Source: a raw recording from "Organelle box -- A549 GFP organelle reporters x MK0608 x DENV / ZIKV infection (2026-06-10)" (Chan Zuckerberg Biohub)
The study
Live human lung adenocarcinoma cells (A549), each well with one GFP organelle marker and one mCherry virus reporter, are imaged with or without dengue or Zika virus, and with the antiviral MK-0608 (described as blocking viral genome replication) or its solvent DMSO. The collection allows comparison of organelles and reporter across these conditions.

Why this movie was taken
It is one of 16 fields of well D2, dengue virus plus 30 µM MK-0608; fields may overlap and are not independent replicates. Top left: GFP-TOMM20, mitochondrial outer membrane. Top right: label-free phase, one plane. Bottom left: mCherry pAL40, a dengue infection sensor; from general knowledge, such sensors are anchored in the endoplasmic reticulum and move to the nucleus when cut by the viral protease. Bottom right: merge, GFP green, mCherry magenta. Spinning-disk confocal, 0.352 µm per pixel. Only four frames, at 0, 6, 12 and 18 h after the first; filming began a few hours after virus was added. Virus dose and time of drug addition are not given. GFP is a maximum projection that may not span the cells' depth; gamma is 0.7, bright parts can saturate, and bleaching, drift and focus are uncorrected. Cells can move, divide or detach unseen between frames.

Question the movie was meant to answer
With virus and drug both present, do the sensor's location and brightness, the mitochondria or the cells change over 18 h, and if so, how?

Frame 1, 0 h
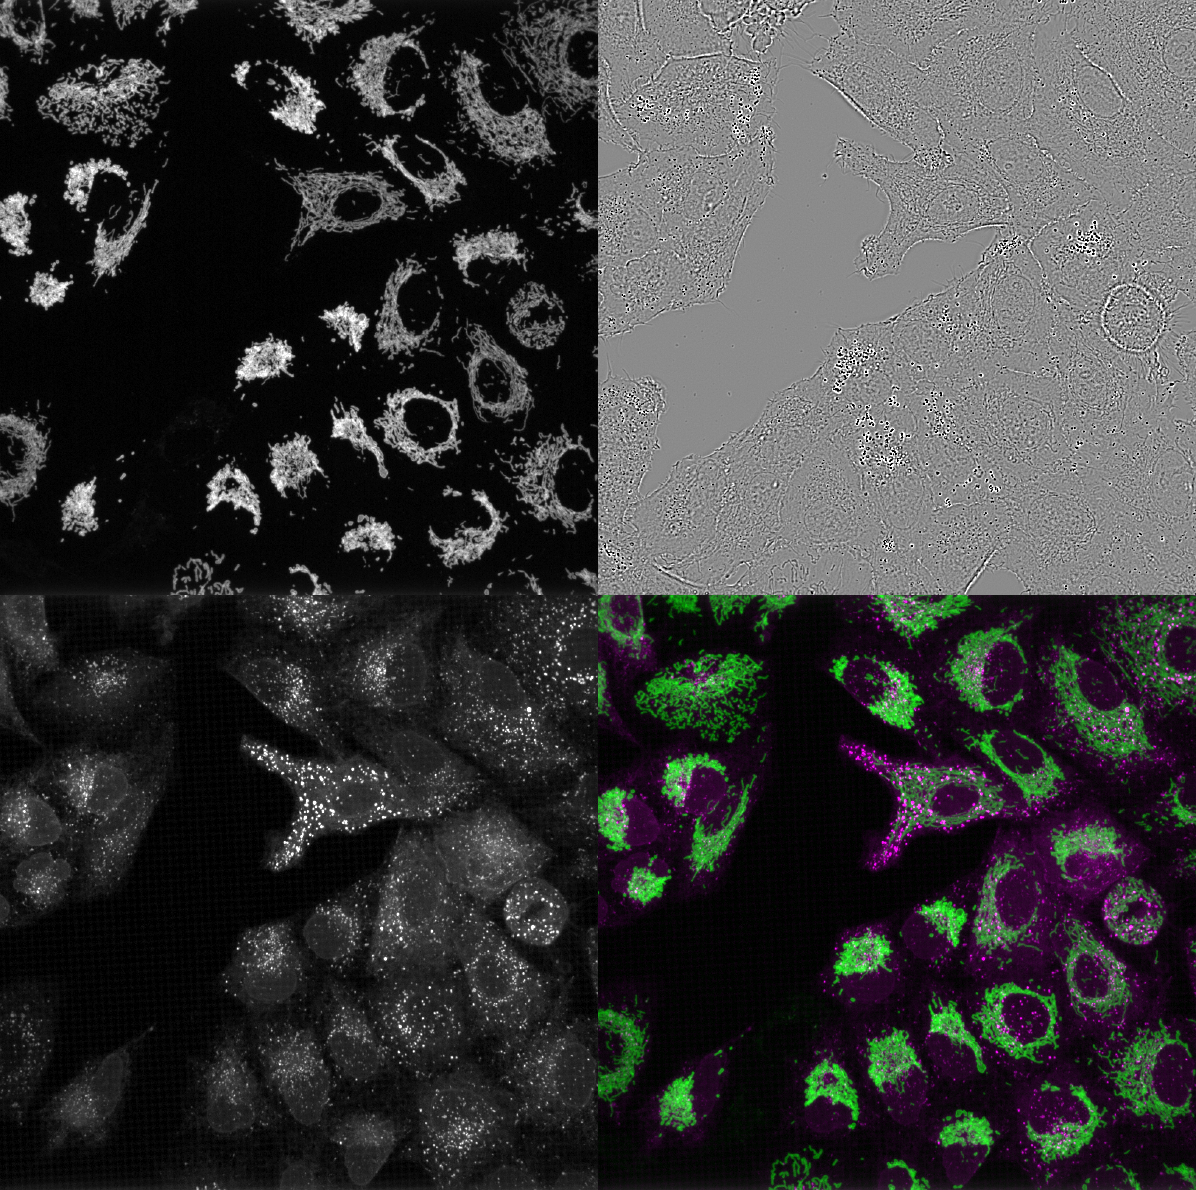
A549 lung cells here face dengue virus and a block on its replication. Dengue's RNA genome is translated at the endoplasmic reticulum, where the viral protease NS2B-NS3 matures the polyprotein and should cut the sensor, freeing mCherry to enter the nucleus. MK-0608, an adenosine analogue, is known to stop the viral polymerase extending RNA. Incoming genomes could still make a little protease, but without amplification the sensor should stay largely uncut. TOMM20 tests whether mitochondria, which dengue elongates in some other studies, stay normal.

The cells form a well-spread sheet around an open gap, and one at its edge extends two broad protrusions. One rounded cell is probably in metaphase, as its organelles surround a central bar lacking sensor signal, so division continues. Mitochondria already vary: some cells hold extended tubular networks around the nucleus, others a dense clump on one side, so neither form can yet be blamed on virus. The sensor is a cytoplasmic haze with many puncta, perhaps mCherry surviving in lysosomes, and the protruding cell has much the brightest puncta. Several nuclei carry faint, smooth signal, but none clearly outshines its cytoplasm. That gives no clear sign of widespread cleavage, though low basal or early cutting remains possible.

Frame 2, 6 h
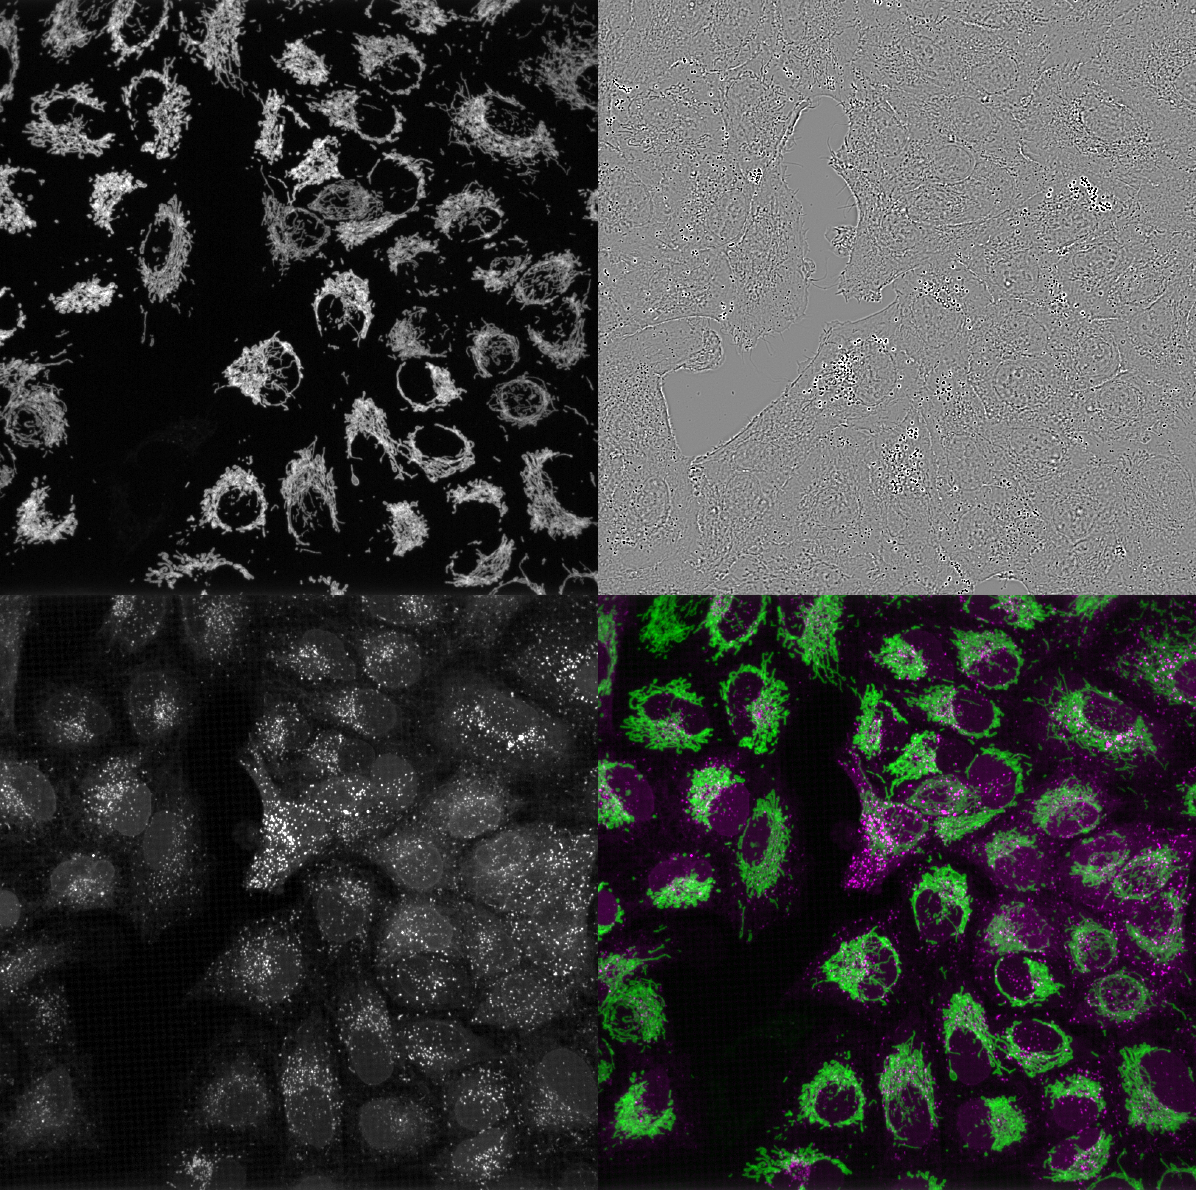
Sensor cutting is probably just starting: mCherry now slightly outshines the cytoplasm in several nuclei, as smooth discs. The typical nucleus has risen from about 0.8 times its cytoplasm to about equal, while the haze is essentially unchanged. Uninfected wells, with or without MK-0608, stay near 0.7 to 0.8 over the same interval, which argues against basal cutting or cell flattening as the source. A little dengue protease, made from incoming genomes or from replication escaping the drug, is the likelier one. The drug is nevertheless probably holding the virus back, because dengue-infected cells given only DMSO already have many strongly filled nuclei and a faded haze by now. Most sensor puncta persist.

The sheet remains healthy and motile, its edges spreading to narrow the gap. The forked bright-puncta cell keeps both tips, but the edge between them has pushed roughly 10 µm into the gap. Two dim mitochondrial networks now lie among its puncta where there was one, so it may have divided. The rounded cell is gone, with smaller cells near its place, so it probably completed mitosis.

Mitochondria open from dense clumps into rings and threads around some nuclei, while other cells keep compact clumps. Uninfected cells show the same mix, so spreading or division could explain it without virus-driven elongation.

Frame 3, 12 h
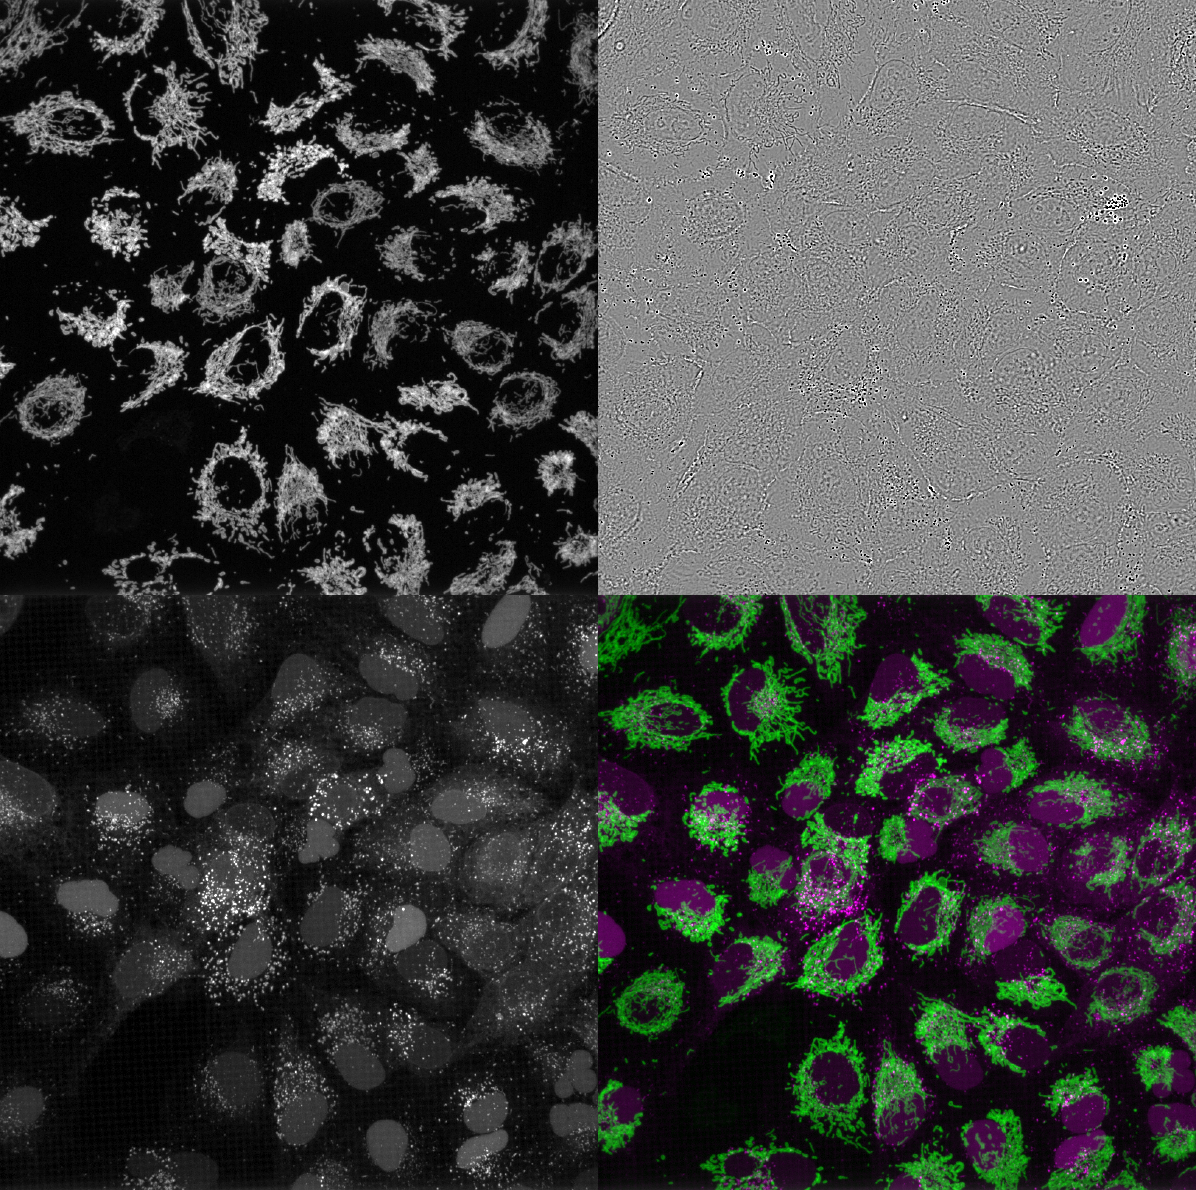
Many cells now probably have cut sensor: smooth mCherry fills their nuclei and clearly outshines a cytoplasmic haze that has dimmed by about a fifth since 6 h. Nearly 30 nuclei exceed their surroundings more than threefold, against a handful at 6 h. Nuclear gain with cytoplasmic loss fits mCherry released from the endoplasmic reticulum. Dengue protease is the likeliest cutter, because uninfected cells, with or without MK-0608, keep their haze and show no such filling at this time. Incoming genomes must then have made enough protease, or the drug arrived late, or replication leaked past it. The drug's effect still shows: in dengue wells with DMSO alone nearly every nucleus is already strongly filled and little haze is left. The response is uneven, as neighbours toward the right still hold haze and dim nuclei.

The sheet has closed its gap without widespread rounding or loss, so nuclear sensor is not accompanied by obvious toxicity. Two separated cells with dim mitochondrial networks now each carry bright puncta, supporting division of the forked cell.

Mitochondria remain mixed: some cells hold short, thick pieces, others rings of long threads, including cells with nuclear mCherry, so no uniform elongation or fragmentation accompanies the sensor's shift.

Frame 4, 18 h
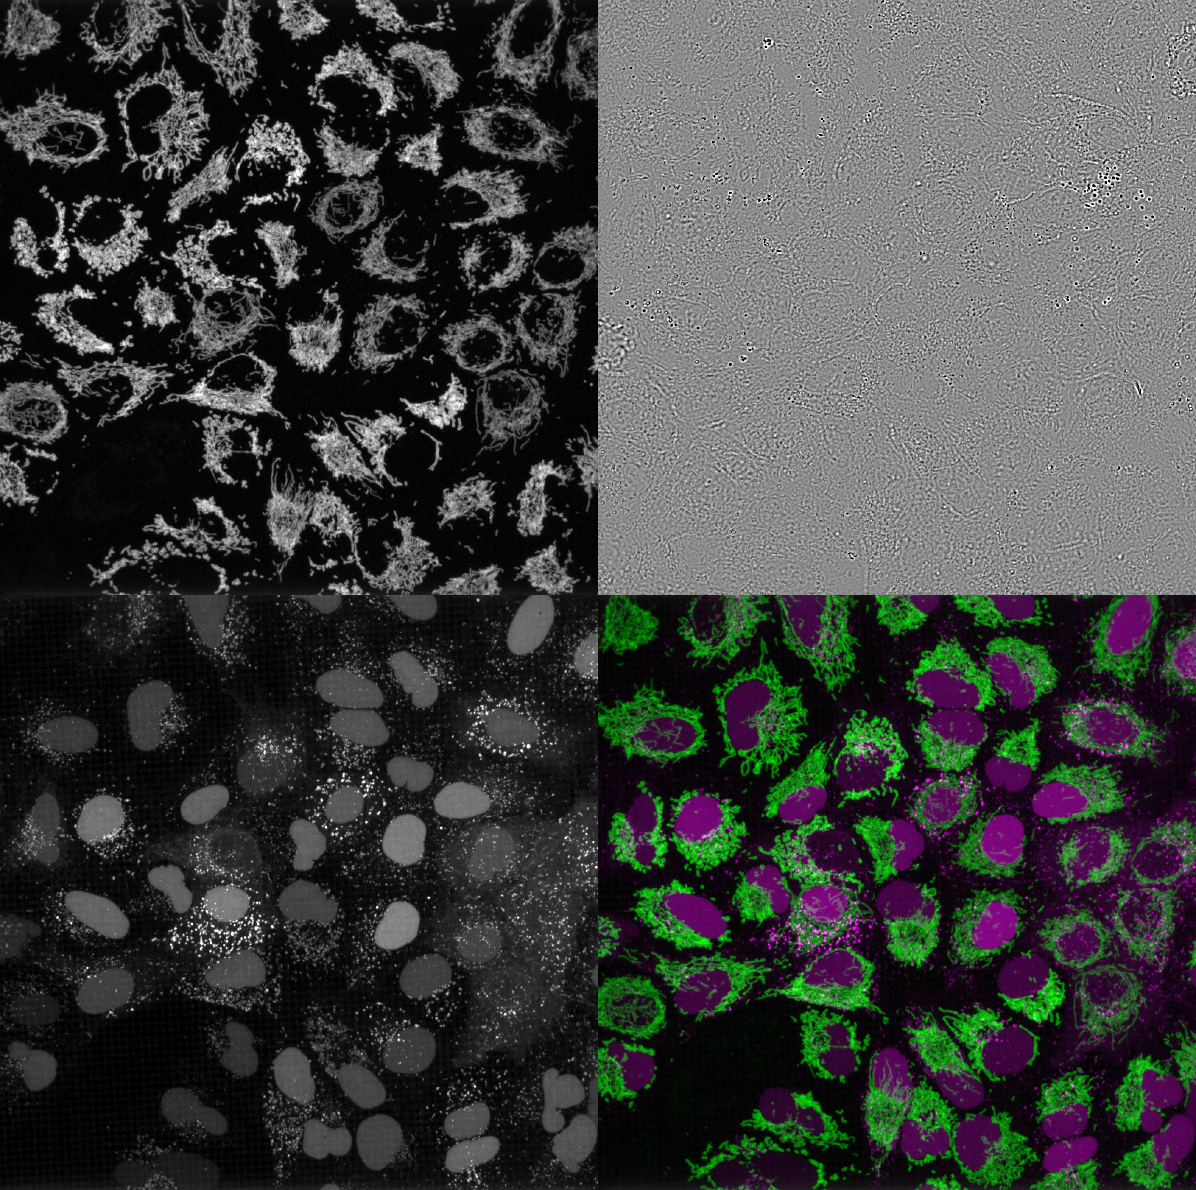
Sensor cutting has probably gone on accumulating: most nuclei now stand out sharply in mCherry, about 40 of them more than threefold above their surroundings, while the cytoplasmic haze has roughly halved since 12 h and nearly gone from many cells. The more central of the two bright-puncta cells, whose nucleus was hard to pick out at 12 h, now has a clearly filled one. Hazy cells on the right still lag, perhaps through less protease or different sensor expression. Uninfected wells still show no nuclear filling, so the widespread rise depends on dengue and means infection of most cells here, with late, partial or leaky drug action. Compared with dengue plus DMSO, this sheet reaches the same loss of haze about 6 to 9 h later, so MK-0608 appears to delay cutting without preventing it. Even slow cutting could build this signal if freed mCherry persists in nuclei, so it does not measure ongoing genome replication.

Mitochondria remain mixed among cells with filled nuclei: some hold short, thick pieces, others long threads, so sensor release still predicts no single shape. The sheet stays continuous. Coarse-textured bodies at two edges may be rounding cells, but one lay at the top edge at 0 h too, and there is no widespread death.

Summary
Dengue translates its genome at the endoplasmic reticulum, where its protease can cut the anchored sensor and send mCherry to the nucleus. MK-0608 should stop genome amplification, leaving only protease made from incoming RNA. At 0 h these A549 cells held the sensor as a cytoplasmic haze with puncta, and nuclei were typically dimmer than their cytoplasm, much as in uninfected wells. Nuclei rose to about equal the cytoplasm by 6 h. By 12 h many were brighter than a fading haze, and by 18 h most were, though a group of neighbours still lagged; the haze had fallen by about 60 % from 0 h. This opposed change is best explained by gradual cleavage, with freed mCherry retained in nuclei. Uninfected cells showed no such shift, so the cutting is very probably viral.

The cells meanwhile kept moving and closed the gap by 12 h. A mitotic-looking cell at 0 h was gone by 6 h, and the bright-puncta cell probably divided. Mitochondria ranged from dense clumps to long threads throughout, with short, thick pieces conspicuous in some cells at 12 and 18 h. Widespread death did not occur.

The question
The movie clearly shows the sensor moving from cytoplasm to nucleus: compare 0 h with 12 and 18 h, with 6 h as a weak intermediate. Nuclear signal brightens as the haze fades, while many puncta persist. Mitochondria change within cells but show no uniform elongation or fragmentation, and uninfected wells hold a similar mix of clumps, rings and threads. The sheet closes and survives; possible rounding cells at its edges are few.

Sister wells narrow the cause. Uninfected cells, with DMSO or MK-0608, kept their haze (down 15 % or less) and filled no nuclei over 18 h, so basal cutting, bleaching and the drug alone do not explain the change. Dengue with DMSO filled many nuclei by 6 h and nearly all by 12 h. MK-0608 therefore appears to delay sensor cutting by about 6 to 9 h without preventing it, as a second field of the same drug-treated well agrees. A related dengue sensor in other cells also stayed out of the nucleus without virus and began to shift about 8 h after infection [PMC9640912]. Whether the late rise comes from incoming genomes, late drug addition or leaky replication remains open. The dose is only a few times the half-inhibitory range of 5 to 15 µM reported for dengue and other flaviviruses [PMC4862633], so leakage is plausible. Few wells were compared, and viral RNA was not measured.

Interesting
1. The most conspicuous lagging cells sit together at 18 h, away from the former gap, and mostly share dim, fine, thread-like mitochondria. They may be a related clone with low reporter expression or little infection. The clustering is fairly clear, its cause unknown; dim networks also occur in bright-puncta cells with filled nuclei. Lineage tracking with viral RNA and NS3 staining would test this.

2. Several sensor-filled nuclei are indented or lobed at 12 and 18 h. Infection is not required for this: uninfected cells also have lobed nuclei, outlined by uncut sensor in the nuclear envelope, and one there became more lobed over time. Perinuclear organelles or division errors might shape them. Whether dengue makes lobing commoner is unknown, because filling itself makes outlines easier to see. A DNA dye in all conditions would decide.

3. Mitochondria stay varied although sensor cutting implies active protease in most cells. Other work in A549 cells found that this protease cleaves mitofusins and impairs mitochondrial fusion [PMC4696832]. The short, thick pieces in some sensor-positive cells could reflect that, but isolated mitochondria were no shorter or thicker overall than in uninfected wells, a coarse test that misses dense clumps. Tracking fusion in single cells against nuclear mCherry would test it.

